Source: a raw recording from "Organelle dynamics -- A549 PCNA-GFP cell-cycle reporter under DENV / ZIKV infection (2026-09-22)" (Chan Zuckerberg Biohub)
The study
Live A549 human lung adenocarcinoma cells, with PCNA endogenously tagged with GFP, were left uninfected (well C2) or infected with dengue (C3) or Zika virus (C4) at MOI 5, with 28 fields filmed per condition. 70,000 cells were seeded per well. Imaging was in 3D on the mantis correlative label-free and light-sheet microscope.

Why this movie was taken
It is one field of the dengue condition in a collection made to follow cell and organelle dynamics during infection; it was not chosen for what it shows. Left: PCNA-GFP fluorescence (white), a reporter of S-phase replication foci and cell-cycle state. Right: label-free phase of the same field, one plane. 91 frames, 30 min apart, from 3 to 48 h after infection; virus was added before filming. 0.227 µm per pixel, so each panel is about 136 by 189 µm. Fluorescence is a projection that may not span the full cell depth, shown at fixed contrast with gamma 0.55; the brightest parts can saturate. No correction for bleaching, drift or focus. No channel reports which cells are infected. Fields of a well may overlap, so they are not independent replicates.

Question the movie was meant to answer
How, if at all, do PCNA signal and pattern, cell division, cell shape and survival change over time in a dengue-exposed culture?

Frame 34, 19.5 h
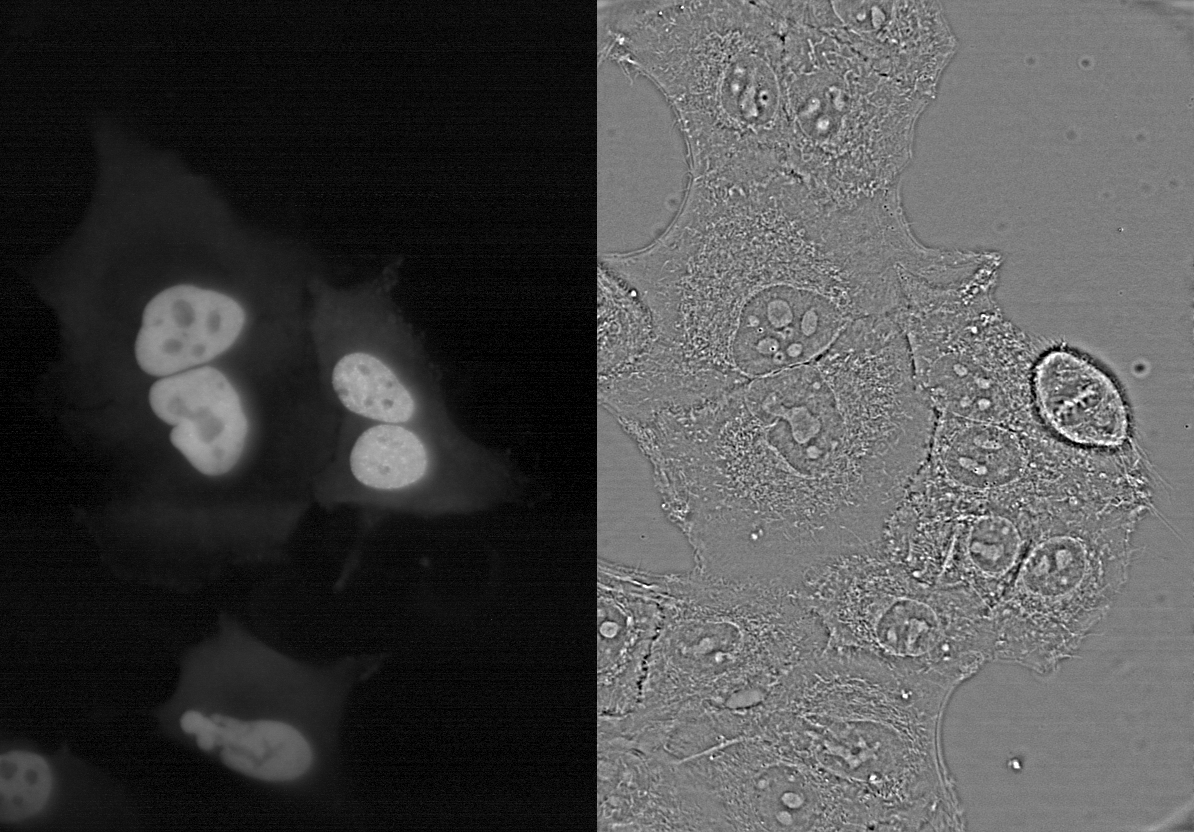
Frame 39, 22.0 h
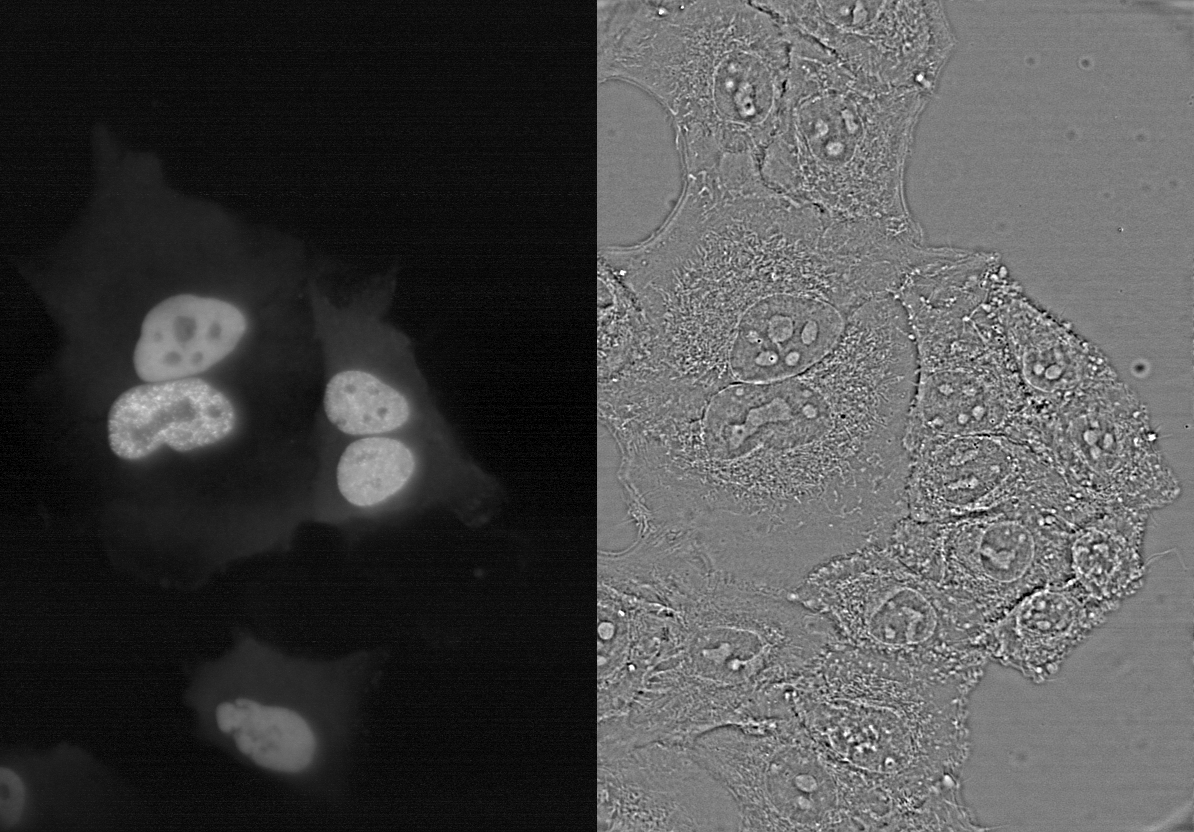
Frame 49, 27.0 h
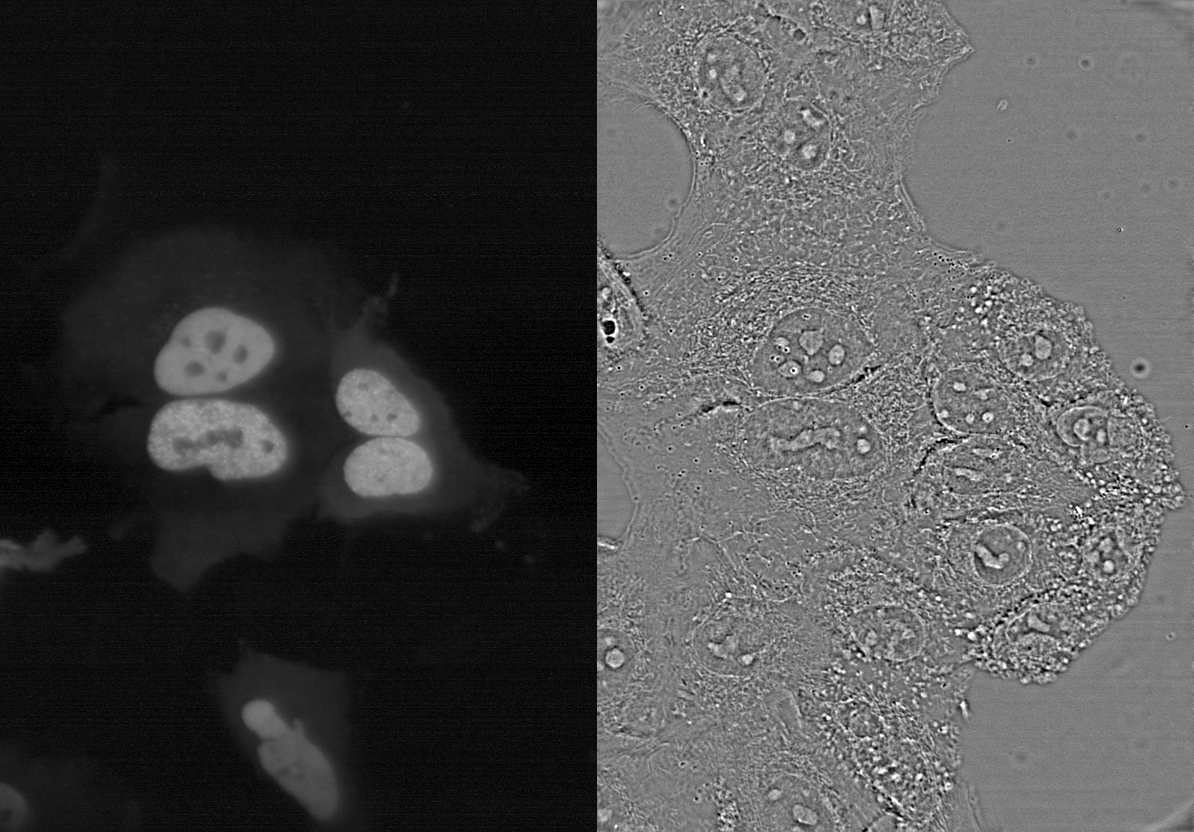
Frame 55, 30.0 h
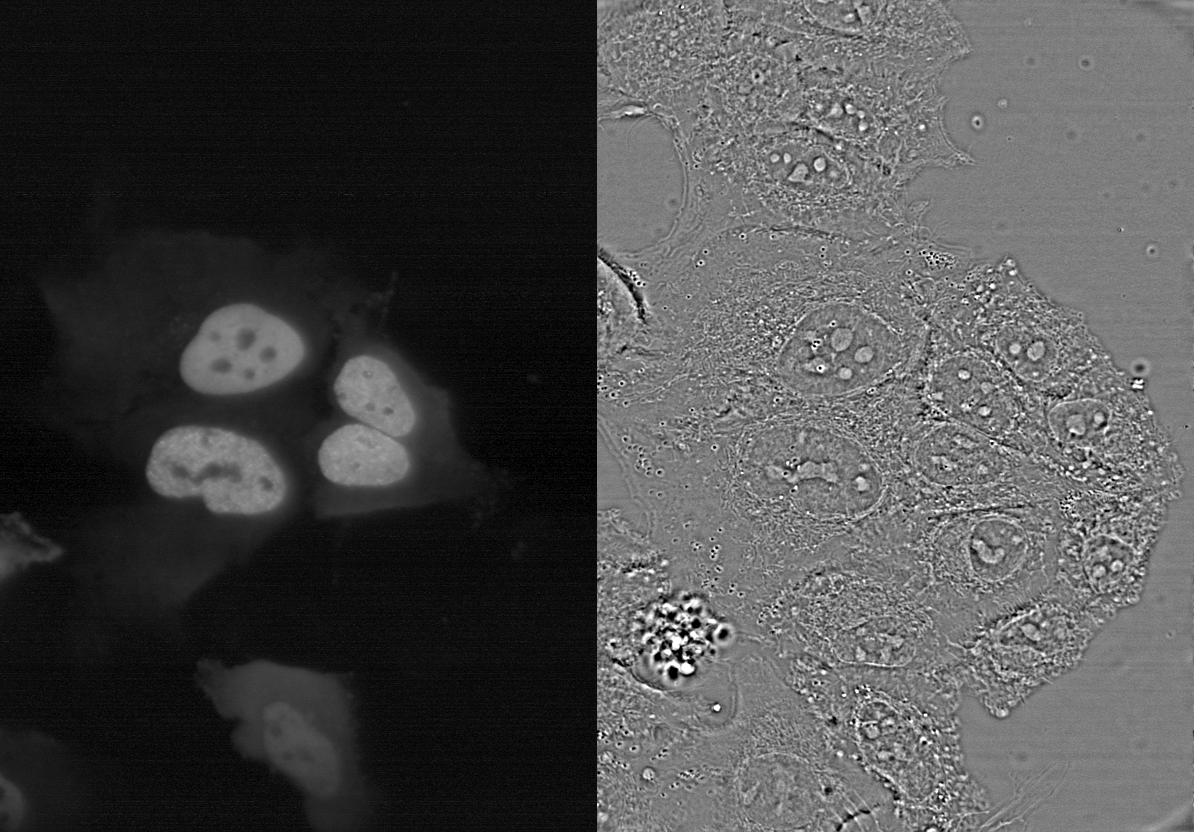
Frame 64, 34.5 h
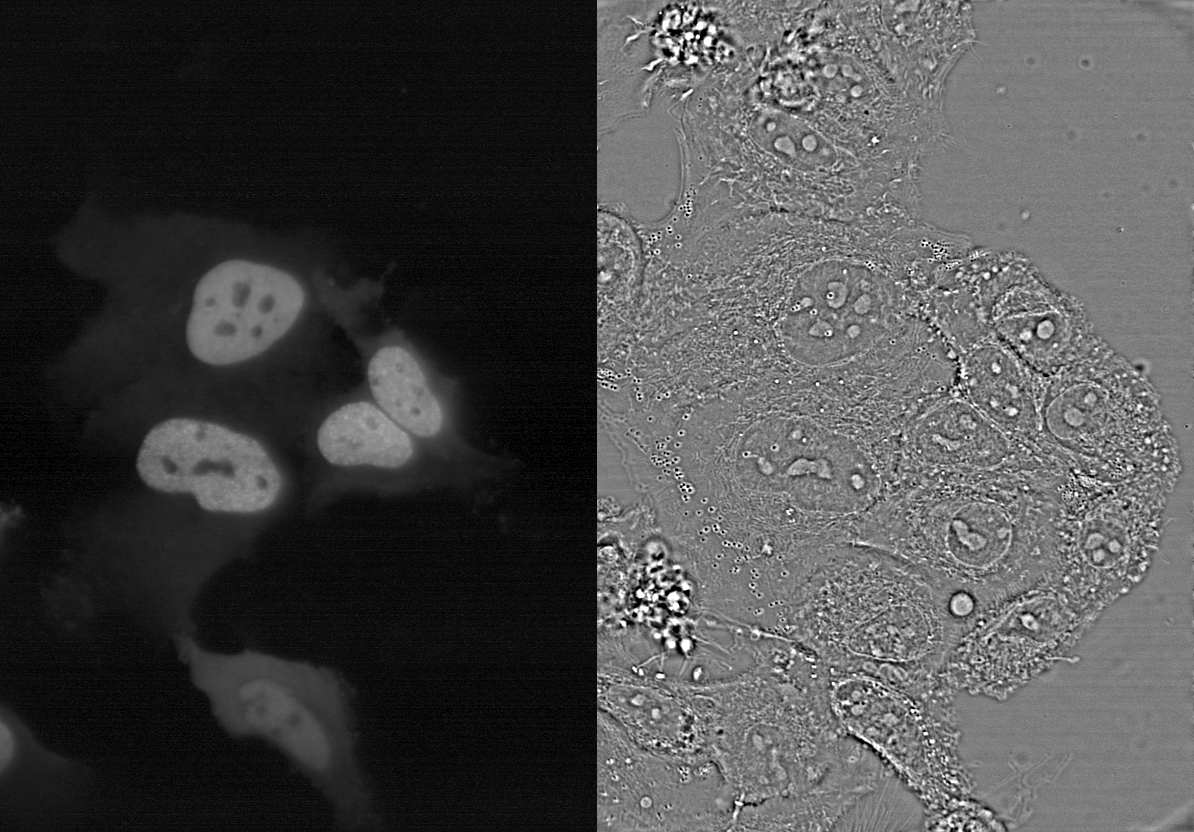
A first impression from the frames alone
Central pair leave bulk S phase, never divide, and keep residual chromatin-like PCNA for about 29 h. Frames: focus contrast collapses by 17.5 to 18.5 h, but granularity stays above that of the smooth neighbour and neither cell rounds up by 48 h. Background comparison: in one uninfected field, labelled cells divided roughly 6 to 12 h after foci cleared and their nuclei became smooth. Inference: unfinished replication, failure to unload clamps, or a checkpoint-imposed G2 arrest. Similar behaviour in both cells would fit a shared inherited cause if they are sisters, but their birth was not filmed.

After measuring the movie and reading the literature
Some dengue-exposed cells seem to stop DNA copying early
In a dengue-exposed culture, four clearly imaged lung cells lost their DNA-copying spots 17 to 20 hours after virus was added without showing the usual coarse last stage, and the three that survived never divided on film, whereas ten of ten uninfected cells chosen for follow-up showed that stage and then divided within about 11 hours; the cause is untested.

What is untested comes first: the dataset has no infection marker, EdU, DNA content or damage marker, and one well per condition. So neither unfinished replication nor a dengue cause is shown.

A cell copying its DNA gathers PCNA into foci whose pattern changes in order: fine foci, a mid-S network with a rim, then a few coarse spots as the last DNA is copied. PCNA then spreads evenly, and the cell divides some hours later.

The first reader was right about the central pair. Both lose their foci at about 17-18.5 h, stay grainier than a smooth neighbour and never divide in the remaining 30 h. The grain is real: at equal brightness the lower nucleus scored 0.047 before S and 0.096 after, while the dimming neighbour stayed near 0.06.

What stands out is a missing stage. The pair goes from a mid-S pattern to diffuse PCNA without coarse late-S spots. A second pair in another field of the well does the same, giving 4 of 4 clear cells. One of them died, and three stayed undivided to 48 h. Three further cases are weaker: an edge cell, a briefly defocused one, and a bilobed cell whose slow fading could be ordinary early-S settling with weak continued replication. One of eight scored dengue cells showed normal coarse late S, cleared smoothly and still did not divide, so failure to divide is not specific to the missing stage.

In three uninfected fields, 10 of 10 cells chosen for follow-up showed the coarse stage and divided within about 11 h. Against a clean contrast: one bright control faded slowly without clear coarse spots and did not divide; three control texture values (0.27-0.39) overlap the dengue values, one coarse by eye and two not followed; and one clear dengue cell's residual grain (0.084) barely exceeds the control maximum (0.076).

Premature end of S is the best reading, at about 55%. The clear cells spent about 7-11 h in S, against 13.5-18.5 h in four controls. Failed clamp unloading fits less well, because most focus signal disperses within two frames. An infection clock is only weakly favoured, since later entrants collapsed later.

The nearest opened paper reports PKR-dependent translation arrest in DENV4-infected A549 cells, with the stress response peaking at 24 h. That could stop DNA synthesis, but this is inference. Compact puncta from about 35 h hint at damage or stalled forks, also untested.

Projection, sampling or display are unlikely to explain the missing stage, because the same settings show it in controls and in the same field. The record reports no result; limited searches found no report of dengue ending S phase early.

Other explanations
1. Normal S completion, then G2 arrest (25%). For: the lower nucleus grew from about 2,200 to 4,200 px; the bottom cell behaves this way; a short S can vary between cells. Against for the pair: no coarse late stage, residual grain.
2. Failure to unload PCNA after finished replication (8%). For: grain for about 30 h. Against: most focus signal disperses in 1-2 frames.
3. DNA-damage checkpoint or p21, or PCNA on stalled or repair sites: a possible proximate cause within the best explanation (about 30%). For: late puncta, no mitosis. No damage marker.
4. Shared inheritance by sisters. Could explain each pair's similarity and was not excluded, but the same behaviour in an unrelated pair makes it unnecessary.
5. Light damage, medium or well effect (about 10%). Controls share the schedule but sit in another single well; not excluded.
6. Imaging artefact (under 5%). The projection may miss part of the depth, but coarse spots are visible with the same projection in controls and in the same-field bottom cell. 30-min sampling is unlikely to miss the stage: it spanned about 3-5 frames in controls viewed closely. Gamma was inverted, and same-cell, same-brightness comparison argues against compression or noise; saturation affects bright controls, not the pair (0.000). Defocus affects C3_0130.

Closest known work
Nearest opened: PMC10653888 (keyword passages). DENV4 and ZIKV in A549; eIF2-alpha phosphorylation after 12 h, peak 24 h, PKR-dependent; translation arrest with DENV4 and not ZIKV. Same cell line, related timing; passages read do not concern DNA replication, PCNA or division. Left as new: loss of replication foci before late S in single live dengue-exposed cells.
PMC9093132 (opened, keyword passages): ZIKV in neural progenitors causes unscheduled mitotic entry despite DNA damage; opposite outcome, other virus and cell.
PMC9469085 (abstract only): Neospora causes host S-phase arrest, with S-subphases scored by PCNA; similar readout, other pathogen.
PMC9937006 (abstract only): coronavirus polymerase binds a host DNA polymerase subunit, with damage response and S-phase arrest; same class of outcome.
PMC4956615 (abstract only): yeast lacking Elg1 retain PCNA on DNA into G2/M; bears on rival 2.
PMC6914801 (abstract only): ATAD5 removes PCNA from stalled forks; shows PCNA can leave unfinished forks.

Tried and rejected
Pattern-persistence correlation: overlaps smooth nuclei, so weak support. Automatic drop detector: also fired on early-S settling (main track 9 at frame 20; other7 track 0 at frame 16; other8 tracks 18 and 25), so exits were confirmed by eye.
Peak texture as a clean separator: rejected. Control detections 6#9 (0.38, small fragment at the edge) and 8#7 (0.39, bright), and followed cell 8#3 (0.27, saturated but coarse by eye), overlap the dengue values. 6#9 and 8#7 were not followed by eye. Bright control 8#6 faded slowly and did not divide; its texture may be compressed by brightness.
A fixed infection clock: claimed in my first draft, now weakened by spread and entry-time dependence. The bilobed cell as a clear case: downgraded. Literature searches for dengue with S phase or PCNA gave no direct match.

